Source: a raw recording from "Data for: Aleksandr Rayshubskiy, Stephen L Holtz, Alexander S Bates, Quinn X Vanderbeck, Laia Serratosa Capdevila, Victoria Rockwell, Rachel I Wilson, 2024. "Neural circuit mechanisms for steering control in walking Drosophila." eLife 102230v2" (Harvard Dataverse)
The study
The authors investigate neural circuits for steering in walking Drosophila. This deposit holds 177 volumetric two-photon trials of the central complex from four experimental and four control flies. File names suggest GCaMP6f in E-PG compass neurons (60D05), with pump puffs (presumably ATP) meant to activate P-EN1 neurons through P2X2.

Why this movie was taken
It is one of the control trials, inferred to carry the P2X2 transgene without a P-EN1 driver. No puff is logged; puff times are unknown. The fly is living, inferred to be tethered on a ball; walking is not shown. Top: green is inferred GCaMP6f (calcium), magenta the red detector (source unknown). Bottom: green dF/F of the same field, black-red-yellow-white for 0 to 2.0, relative to each pixel's 20th percentile. There are 250 frames, 0.2421 s each, covering 60.5 s. Each averages 3 volumes of 16 planes (nominal 6 µm step), so depths overlap. Images are smoothed and not motion-corrected, so brain movement can change dF/F; mottling in dim areas may be noise. The neuropil is not named (possibly the ellipsoid body) and may leave the field; scale and orientation are unknown.

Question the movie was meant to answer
How, if at all, does the calcium signal change in position and strength over the trial in a control fly?

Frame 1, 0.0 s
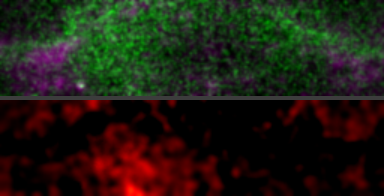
The labelled cells are probably E-PG compass neurons. In other work, each E-PG neuron occupies a wedge of the ellipsoid body and sends an axon to the protocerebral bridge. Local excitation and broad inhibition confine their activity to one bump, whose position tracks the fly's heading. P-EN neurons, which carry turning signals, push this bump around the ring as the fly rotates. The experiment asks whether forcing P-EN1 activity with ATP through P2X2 shifts the compass. This fly presumably has no P-EN1 driver, so a puff should not recruit those cells directly, and any bump movement should come from the fly's own turning, visual input or drift, or from leaky P2X2 expression or the puff itself.

At the start, calcium is unevenly distributed across the arbors. GCaMP6f fluorescence fills much of the neuropil, but the rise above each pixel's own low baseline is concentrated in one broad sector on one flank, reaching the edge of the field, while the middle and most of the opposite half sit near baseline. That fits a single bump of modest strength, perhaps partly cut off by the field. Weaker patches at the upper corners may be noise or slight brain displacement. One frame cannot show whether the sector is moving.

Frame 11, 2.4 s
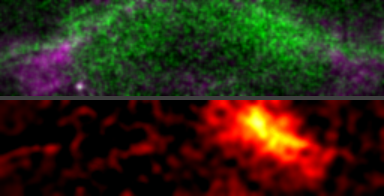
The E-PG population has moved its activity to the opposite flank of the neuropil, where it now forms one strong bump. The starting sector had lost its calcium elevation by 0.5 s, when no clear peak stood out, and by 0.7 s the other flank was active. This sector then dimmed through 1.2-1.9 s without the focus returning to the first flank, and surged by 2.4 s to a peak dF/F of about 1.6, extended along the arc.

One peak replacing another fits ring competition, in which active wedges suppress distant ones through inhibition. The crest stayed near baseline during the switch, while the lower edge of the field rose weakly at 0.7-1.0 s. A fast turn may therefore have swept the bump through the unimaged part of the ring, but a jump remains possible. The later surge is a change in strength more than position, and in other work bump amplitude varies with turning speed (PMC5440168). The raw GCaMP6f rises there too while landmarks barely shift, so sideways brain movement is an unlikely cause. A puff effect cannot be judged.

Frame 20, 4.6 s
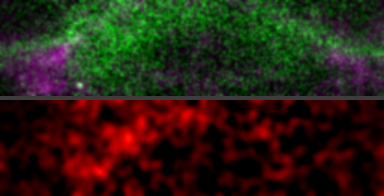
The E-PG population loses its strong bump on the far flank and passes weak activity over the crest to the flank where activity started. Calcium stayed high through 2.9 s while the bump spread along the arc. It fell sharply by 3.2 s and kept declining to a weak level by 3.9 s. GCaMP6f clears over a few hundred milliseconds, so firing in those wedges probably dropped early, with some residual activity or indicator decay stretching the tail.

Activity never quite vanishes: the crest holds a weak rise through 3.2-3.9 s and becomes the strongest sector at 4.1 s, when a faint arc spans it. The opposite flank rises at 4.4 s and is clearer at 4.6 s, reaching toward the crest, with dF/F far below the earlier peak. This order, far flank, crest, starting flank, favours a weak bump travelling around the ring over a fade and separate re-formation, though the low signal leaves some doubt. The raw GCaMP6f rises on the starting flank too and landmarks hold nearly still, so this is probably neural. Lower bump strength may mean weaker drive; without walking data its cause is a guess.

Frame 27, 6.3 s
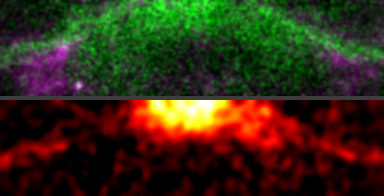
The E-PG population shifts its activity from the starting flank to the crest of the arc and builds a strong bump there. The rebuilding described at 4.6 s first faltered, with little elevation left by 5.1 s. The same wedges then rose briefly at 5.3-5.6 s. By 5.8 s weak calcium extended from that flank to the crest, which already held the peak, and between 6.1 and 6.3 s the crest surged to the top of the dF/F scale, with a shoulder on the far flank, while the starting flank fell to baseline.

This ordered handover favours travel around the ring more than the earlier 0.5-0.7 s switch did, though fading and regrowth remain possible. Probably the fly turned, and P-EN input advanced the bump as excitation strengthened. The bump is cut off by the field, so its true peak may lie outside. Raw GCaMP6f brightens at the crest too, supporting a neural rise. Thin labelled processes along both lateral margins brighten faintly as well; they may be E-PG axons, which in other work also run to the gall (PMC5440168), carrying activity out of the ring.

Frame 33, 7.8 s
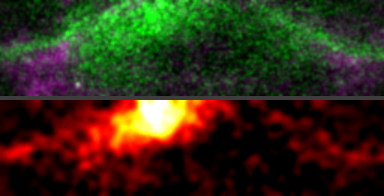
The E-PG population keeps one strong bump and walks it back from the crest toward the flank where activity began, reversing its previous direction. Calcium held near the top of the scale at the crest through 6.8 s, while the shoulder on the far flank faded. The bump then weakened to a smaller peak by 7.3 s, already shifted slightly toward the starting flank. It surged again at 7.5-7.8 s with a tail down that flank, as wedges on the other side of the crest fell to near baseline.

Successive positions overlap, so this is the clearest sliding so far, though over less than a bump width. In a ring network, one P-EN population outweighing the other would excite the leading wedges while inhibition silences the trailing ones; probably the fly turned back modestly. The dip could reflect briefly weaker drive, or a depth shift, since lateral landmarks barely move. A control fly's bump thus reverses without any identifiable puff.

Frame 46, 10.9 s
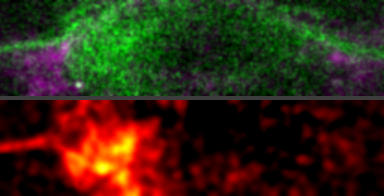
The E-PG population completes the reversal begun at 7.8 s: its bump slides off the crest onto the starting flank and then stays there. At 8.3 s active wedges still spanned both places, with the peak at the crest and a strong tail down the flank. By 8.7 s the crest had dimmed and the flank held the peak. The overlap supports travel around the ring, probably driven by a continued turn through P-EN input.

From then on, strength changes more than position. The flank bump held steady through 9.2 s, surged by about half to the top of the dF/F scale at 10.0 s and fell back by 10.4 s, while most of the opposite half stayed near baseline, as broad inhibition would produce. By 10.9 s the weaker bump extends slightly farther from the crest, perhaps a slow drift. Raw GCaMP6f follows the surge, supporting a neural change, possibly altered walking drive. The thin lateral process brightens in step with the flank bump, as the axons of the active wedges might, so it need not signal brain or depth movement.

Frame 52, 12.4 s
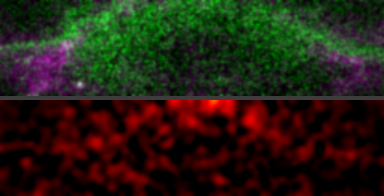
The E-PG population lets its flank bump run down almost in place, then loses it as weak activity appears at the crest. The same flank wedges stay active through 11.9 s, but their peak dF/F falls from about 1.3 to 1.0, with most of the drop by 11.4 s. The peak sits slightly farther from the crest at 11.2-11.4 s and is back by 11.9 s, so the slow drift suggested at 10.9 s is not sustained. The bump then fades at 12.1 s and is near baseline by 12.4 s, within GCaMP6f's decay time if firing stopped abruptly.

At 12.4 s the crest and its far shoulder rise faintly, and raw GCaMP6f brightens there too. This may be the start of another handover toward the crest, as at 5.8-6.3 s, but no intermediate peak shows continuous travel. Excitatory drive probably weakened first, perhaps because the fly slowed, before a turn shifted the balance; without walking data, both are guesses.

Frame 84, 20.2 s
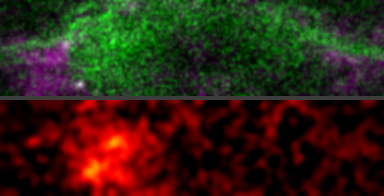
The E-PG population keeps relocating one bump around the ring, and two of the transfers probably use the part below the field. The handover suspected at 12.4 s is borne out: by 13.6 s moderate calcium runs from the crest down the far flank. It weakens through 14.6 s while the starting flank takes over by 15.1 s and is strongest near 15.8 s. That bump fades by 16.3 s as the lower edge of the field brightens weakly; at 16.5 s the far flank lights up, and the bump then climbs toward the crest by 17.7 s. It slides back down the far flank to only a weak bump by 19.0 s. At 19.2-19.4 s the lower edge brightens again, together with the lowest part of the starting flank, and by 19.7-20.2 s the bump occupies that flank.

The order of far flank, lower edge and starting flank, and its reverse at 16.3 s, favours passage around the unimaged side in both directions over a jump, although the edge signal is weak. Probably the fly turned repeatedly. Each clear peak leaves the opposite flank near baseline, as ring-wide inhibition predicts. Raw GCaMP6f follows the main peaks while landmarks barely shift, favouring neural changes. No puff effect can be assigned.

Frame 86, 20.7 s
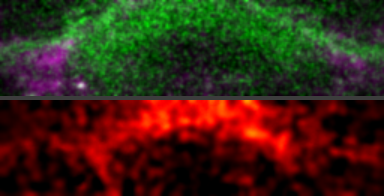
The E-PG population sweeps its bump from the starting flank onto the crest in about half a second, with its leading edge reaching the far shoulder, the fastest handover so far with a visible intermediate. At 20.4 s the peak had already climbed toward the crest, with a leading edge reaching the top of the field and the far half still quiet. By 20.7 s moderate calcium spans the whole crest, peaking there and reaching nearly as strongly onto the far shoulder, while the starting flank keeps only a weak remnant.

This ordered recruitment favours travel around the ring over a jump, and shows that the quick switch near 0.5-0.7 s could also have been a sweep. Probably a fast turn drove it through P-EN input. The breadth need not mean more wedges firing together, because GCaMP6f decay and averaging of three volumes smear a moving bump. Raw GCaMP6f shifts likewise while landmarks barely move, supporting a neural change.

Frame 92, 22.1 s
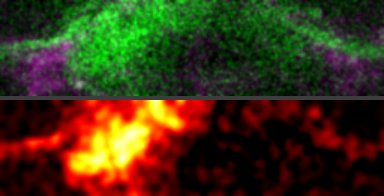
The E-PG population reverses its bump almost at once, strengthens it at the crest, then carries it down the starting flank. The far-shoulder activity at 20.7 s was therefore a brief excursion, not a settled handover. By 20.9 s the peak lay clearly at the crest. Between 21.1 and 21.4 s its dF/F saturated the scale over a broad area, among the strongest activity so far, while the far shoulder fell near baseline. Amplitude thus rose before most of the travel: the bump leaned toward the starting flank through 21.6 s, extended down it by 21.9 s, and is centred there at 22.1 s, weaker, with a remnant at the crest.

The overlapping positions support continuous movement around the ring. Probably the fly turned back, with P-EN input exciting wedges on the leading side while inhibition quieted those behind. Raw GCaMP6f follows the surge and slide. Thin processes on both sides brighten at 21.4-21.6 s while the red reference holds steady, so they more likely carry the active neurons' own calcium, perhaps in axons toward the gall, than report a depth shift.

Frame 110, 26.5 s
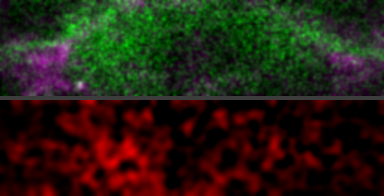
The E-PG population keeps its bump on the starting flank for about three seconds while its strength swings, makes one short excursion toward the crest, then lets it collapse. The slide from the crest finished by 22.8 s, when the crest remnant was gone and the peak sat lower on the flank. The same wedges saturated the dF/F scale through 23.8 s, dropped to a moderate level by 24.3-24.5 s and surged again at 25.0 s. At 25.3-25.5 s the strong bump moved up toward the crest, and by 25.8 s it was back on the flank, weaker. By 26.5 s only a faint rise remains there, and no other sector has taken over.

Between 22.8 and 25.0 s amplitude varies far more than position, as expected if recurrent excitation and inhibition hold the heading estimate while walking-related drive changes its gain. The excursion probably reflects a small turn and return. The fly may then have slowed or stopped. Processes on both sides brighten with these swings while the red reference stays steady, and the far half stays quiet, favouring a neural change over a depth shift.

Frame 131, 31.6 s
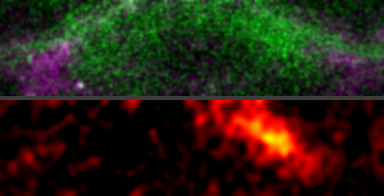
The E-PG population rebuilds its bump where it had collapsed, holds it with swinging strength, carries it low on the flank to the field's edge, then activates the far side. Calcium was weak and diffuse at 27.2 s, but by 28.2 s the starting flank was back near the top of the dF/F scale. The return to the same wedges suggests the ring kept its heading estimate through the lull, perhaps in activity too weak to resolve, although an unchanged visual cue could also have restored it. The bump halved at 28.7 s, recovered by 29.6 s, then slid down the flank and was strong at the lower edge by 30.4 s, leaving a faint remnant there at 30.6 s.

Weak activity appears from the crest to the far flank at 30.9 s and grows there to a peak dF/F of about 1.2 by 31.6 s. Probably the fly turned and the bump left through the unimaged part of the ring, but no signal along the lower edge traces that route, so a jump remains possible. Each strong bump leaves the other side darker, as activity-dependent inhibition predicts. The lateral process brightens with the flank bump while the red reference holds steady, as active axons might.

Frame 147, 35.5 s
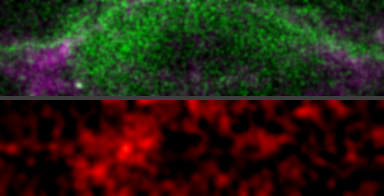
The E-PG population strengthens its far-flank bump for about a second and a half, shuts it down in about half a second, then shows only brief weak activity at the crest and on the starting flank. The wedges gain calcium from 31.6 s and saturate the dF/F scale at 33.0-33.3 s. The bump draws in from the crest as it peaks, becoming more compact and slightly farther out, while the other half stays near baseline. Recurrent excitation with stronger drive, balanced by broad inhibition, could produce this sharpening, with little change of heading.

The loss runs from 33.5 to 34.0 s. GCaMP6f decay could explain a loss this fast if firing stopped abruptly, perhaps because the fly slowed. A faint far-shoulder remnant shows at 34.3 s, no sector stands out at 34.7 s, and weak activity flickers between crest and far flank at 35.0 s. At 35.5 s the starting flank rises weakly, in raw GCaMP6f too. The ring thus briefly reused wedges near those it had left before favouring another site, so a turn during the lull is possible, but at this strength the bump may simply be unstable.

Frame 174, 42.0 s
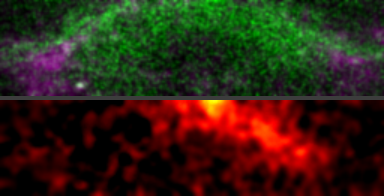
The E-PG population alternates weak activity between the two sides for about six seconds, with one moderate crest bump early on, then builds a stronger bump at the crest. The weak starting-flank rise of 35.5 s gives way to a crest bump at 36.0-36.2 s with an arm on the far flank. By 36.7 s, after one fading frame, activity sits low on the starting flank, where it lasts to 37.9 s. The far flank replaces it at 38.1 s and holds through 39.1 s. No sector stands out at 39.6-39.8 s. A faint starting-flank rise is clearest at 41.3 s, and by 41.8-42.0 s calcium peaks at the crest, cut off by the field, with a broad arm down the far flank.

These relocations at low amplitude weaken my suggestion that a faint bump means the fly stopped turning. Several exchanges take only a quarter to half a second and skip the wedges between, as a jump, a very fast turn or passage outside the field would. The final surge probably reflects restored drive. Raw GCaMP6f brightens there too while landmarks barely shift, favouring a neural rise.

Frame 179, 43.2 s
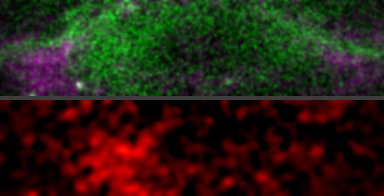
The E-PG population moves its bump from the crest down the far flank, dims it there, then activates the starting flank without visibly recrossing the crest. By 42.3 s the crest had faded and the peak lay on the far flank, where it held through 42.5 s. It weakened by 42.8 s as a small rise appeared low on the starting side, at the edge of the field. Only faint, scattered calcium remained along that lower edge at 43.0 s, hardly above noise, and by 43.2 s a weak bump filled the starting flank while the crest and far flank were near baseline.

If this is a ring, the order fits a bump continuing in one direction through its unimaged part and re-entering from below, as at 19.2-19.4 s, probably during a sustained turn. A jump to a new site remains possible, because the two flanks were briefly active together at 42.8 s and activity was so weak at 43.0 s. Raw GCaMP6f shifts sides too while landmarks barely move, favouring a neural change.

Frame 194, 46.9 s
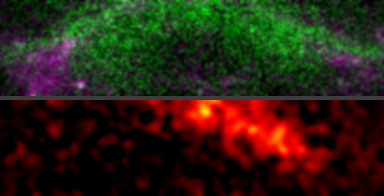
The E-PG population keeps weak activity mostly on the starting flank, falls nearly silent, then builds a bump from the crest down the far flank. The starting-flank bump was already fading at 43.7 s. At 44.5 s weak calcium lay on the far flank and its shoulder for a single frame, and by 44.7 s it was back on the starting flank, where it lingered to 45.2 s. Such a brief flicker need not mean that the represented heading changed. No clear bump stood out at 45.7-46.4 s. By 46.9 s peak dF/F reached about 1.1 along the crest and far arc, half the scale, while the starting half darkened, as broad inhibition predicts.

The one-way circulation proposed at 43.2 s is neither supported nor excluded, because activity is too weak before 46.4 s to follow. The rise within about half a second probably reflects restored drive, perhaps renewed walking or turning, with recurrent excitation amplifying one site. The bump's breadth may include smear from movement. Raw GCaMP6f brightens along the same arc while landmarks barely shift, favouring a neural rise; no puff can be assigned.

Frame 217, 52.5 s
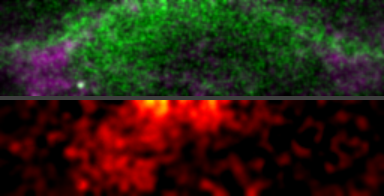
The E-PG population concentrates its bump at the crest, loses it, restores activity on the far flank, then carries it back over the crest onto the starting flank. The crest strengthened to a peak dF/F of about 1.6 at 47.4 s, with the far flank as a weaker arm. The bump then weakened through 47.9 s, leaned back to the far flank and was close to baseline by 48.8 s. It re-formed on the upper far flank by 49.3-49.6 s and strengthened by 50.5 s while the starting half stayed quiet. As at 28.2 s, return near the same site suggests that the ring kept its heading estimate in weak activity, or that a steady visual cue restored it.

By 51.5 s a weaker bump had shifted to the crest, where it surged at 52.2 s, and by 52.5 s the peak lay just past it, with broad, moderate activity down the starting flank. This order favours travel across the crest, probably during a turn, with smear adding breadth. It argues against the one-way circulation proposed at 43.2 s continuing here. Raw GCaMP6f shifts likewise while landmarks barely move, favouring a neural change.

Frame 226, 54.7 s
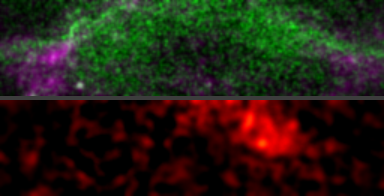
The E-PG population finishes carrying its bump onto the starting flank, then reverses and takes it back over the crest to the far flank. At 53.0 s the starting flank held a compact bump with a peak dF/F of about 1.5 and the crest had emptied. The bump sat slightly lower and weaker at 53.2 s and fell to a diffuse remnant by 53.5 s. It surged again at 53.7 s, now on the upper starting flank toward the crest, and lay nearer the crest at 53.9 s. After a second dip at 54.2 s, with weak signal on both sides of the crest, it ran from the crest down the far side at 54.4 s and formed a compact bump on the upper far flank at 54.7 s with the starting flank dark.

The ordered return favours travel around the ring, probably during a turn back. The first dip coincides with the reversal and the second with the crossing, so drive may have wavered, or smear may have weakened a moving bump. Raw GCaMP6f follows each position. A process beside the starting flank sharpens at 54.7 s, but landmarks barely shift through this sequence.

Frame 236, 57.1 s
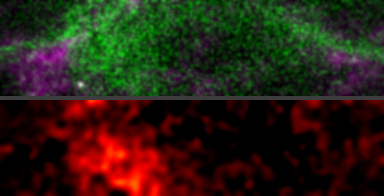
The E-PG population switches its bump from the far flank to the starting flank within about 0.7 s, then holds it low there. The far-flank wedges stayed active at 55.2 s, but by 55.4 s only weak, scattered calcium remained. A faint rise appeared halfway down the starting flank at 55.6 s, and by 55.9 s a weak bump lay lower, while the crest stayed near baseline. It sagged toward the lower edge of the field at 56.6 s, then strengthened modestly and spread back up the flank by 57.1 s, with the far half dark.

The quiet crest resembles 43.2 s and could mean passage through an unimaged part of the ring, probably during a fast turn. The first rise lying partway up the flank, rather than at its lower end, leaves a jump, or a crest crossing too quick and weak to resolve, equally open. The later steadiness suggests a held heading, with drive changing bump strength. Raw GCaMP6f brightens on the same flank while landmarks barely move, favouring a neural change. Extra signal along the flank's outer margin lies over labelled fibres and may be calcium in the axons of the active wedges.

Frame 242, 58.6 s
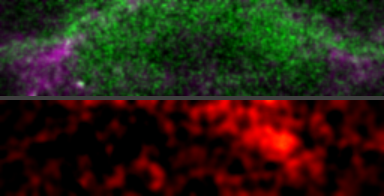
The E-PG population holds its bump on the starting flank until 57.8 s, then hands activity to the far flank within about 0.8 s. While held, the bump sits slightly lower on the flank at moderate strength. It fades in place by 58.1 s, fast enough that firing there probably fell abruptly. At 58.3 s only a low remnant on the starting flank and a faint rise on the upper far flank remain. By 58.6 s a moderate bump occupies the far flank, with an arm toward the crest, and the starting flank is near baseline.

Weak signal at two separate sites fits one focus decaying as another wins through ring inhibition, as in a jump, but a fast turn with lingering GCaMP6f calcium signal would look similar. The arm toward the crest hints at a crest crossing, while the low remnant leaves the unimaged route possible. Raw GCaMP6f changes sides too while landmarks barely move, favouring a neural change.

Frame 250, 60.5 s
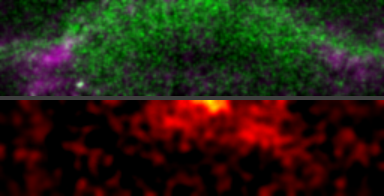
The E-PG population draws its far-flank bump up to the crest, lets it fade, then rebuilds activity at the crest, where it is strongest as the trial ends. Calcium was already weaker and stretched toward the crest at 58.8 s, and the crest held the peak at 59.0 s with an arm on the far flank. Only a small crest focus remained at 59.3 s. Weak activity leaned from the crest down the starting flank at 59.5 s. From 59.8 s the crest strengthened, with the peak briefly on the upper far shoulder at 60.3 s and back at the crest, cut off by the field, at 60.5 s.

The shift to the crest before the dip favours a short slide around the ring. The lull probably reflects weakened drive, and the recovery renewed recurrent excitation at that site. The small later shifts could be modest turns or noise in a broad bump. Raw GCaMP6f brightens at the crest while landmarks barely move, favouring a neural rise.

Across the trial, this control fly's activity changes flanks and strength repeatedly, so such changes alone cannot identify a puff response; without puff times, none can be excluded either.

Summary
The labelled cells are probably E-PG compass neurons, whose local excitation and broad inhibition hold one activity bump; in other work it tracks heading and P-EN neurons shift it during turns (PMC5440168). Here one sector usually dominates while the opposite side stays near baseline. The bump changed flanks by 0.7 s, strengthened at 2.4 s, weakened over the crest by 4.1 s, built up there at 6.3 s and slid back to the starting flank by 8.7 s. It changed sides around 16.3-16.5 and 19.2-19.4 s, probably through the unimaged part of the ring. It swept over the crest at 20.4-20.7 s, reversed, then held the starting flank from 22.8 to 25.8 s while its strength swung, with one short excursion toward the crest. After a collapse at 26.5 s it re-formed there by 28.2 s, slid off low at 30.4 s, and occupied the far flank at 31.6-33.5 s. Mostly weak alternation followed until about 42 s. Further exchanges and lulls followed, with strong bumps at 47.4 and 53.0 s, ending at the crest at 60.5 s. Turning and changing drive probably explain this, but walking is not shown.

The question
The movie answers partly. Calcium clearly changes in both position and strength: the starting flank dominates at 10.9 s, no strong bump stands out at 26.5 s, the crest and far flank dominate at 46.9 s, and the crest at 60.5 s. Raw GCaMP6f follows the main changes, sideways displacement is small and does not follow them, and the red reference stays steady, so they are probably neural, although a depth effect on amplitude is not fully excluded. Another trial of the same fly also without a logged puff shows similar wandering and swings. Neither a lasting drift nor a single stereotyped response stands out. The full ring angle cannot be followed because the neuropil may leave the field. Without puff times or walking data, the movie cannot attribute changes to turning or establish whether a puff had any effect.

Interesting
First, bump strength varies without much movement, as at 22.8-25.0 s and 28.2-29.6 s. Drive linked to walking may set gain separately from heading. I am fairly confident in the dissociation, less in its cause. Thin lateral processes brighten with the starting-flank bump and may be E-PG axons running toward the gall. Ball tracking and a calcium-independent label in the same neurons would test both.

Second, activity returns to about the same site after lulls (26.5-28.2 s, 48.8-49.6 s). Weak activity may preserve the heading estimate, but a visual cue could restore it and other lulls ended elsewhere (35.5 s). Confidence is low to moderate. Lulls could be compared in darkness and with a displaced cue, imaging the whole ring.

Third, some handovers cross the crest visibly (20.4-20.7, 52.2-53.0 s), whereas others pass a brief rise at the lower edge (16.3-16.5, 19.2-19.4 s) or simply reappear on the other flank (36.7, 43.2, 55.9 s). The bump may travel both ways around the ring, or sometimes jump. Confidence in the visible sweeps is fairly high, moderate for the two lower-edge passages, and low for the rest. Faster whole-ring imaging with turning velocity would separate these.

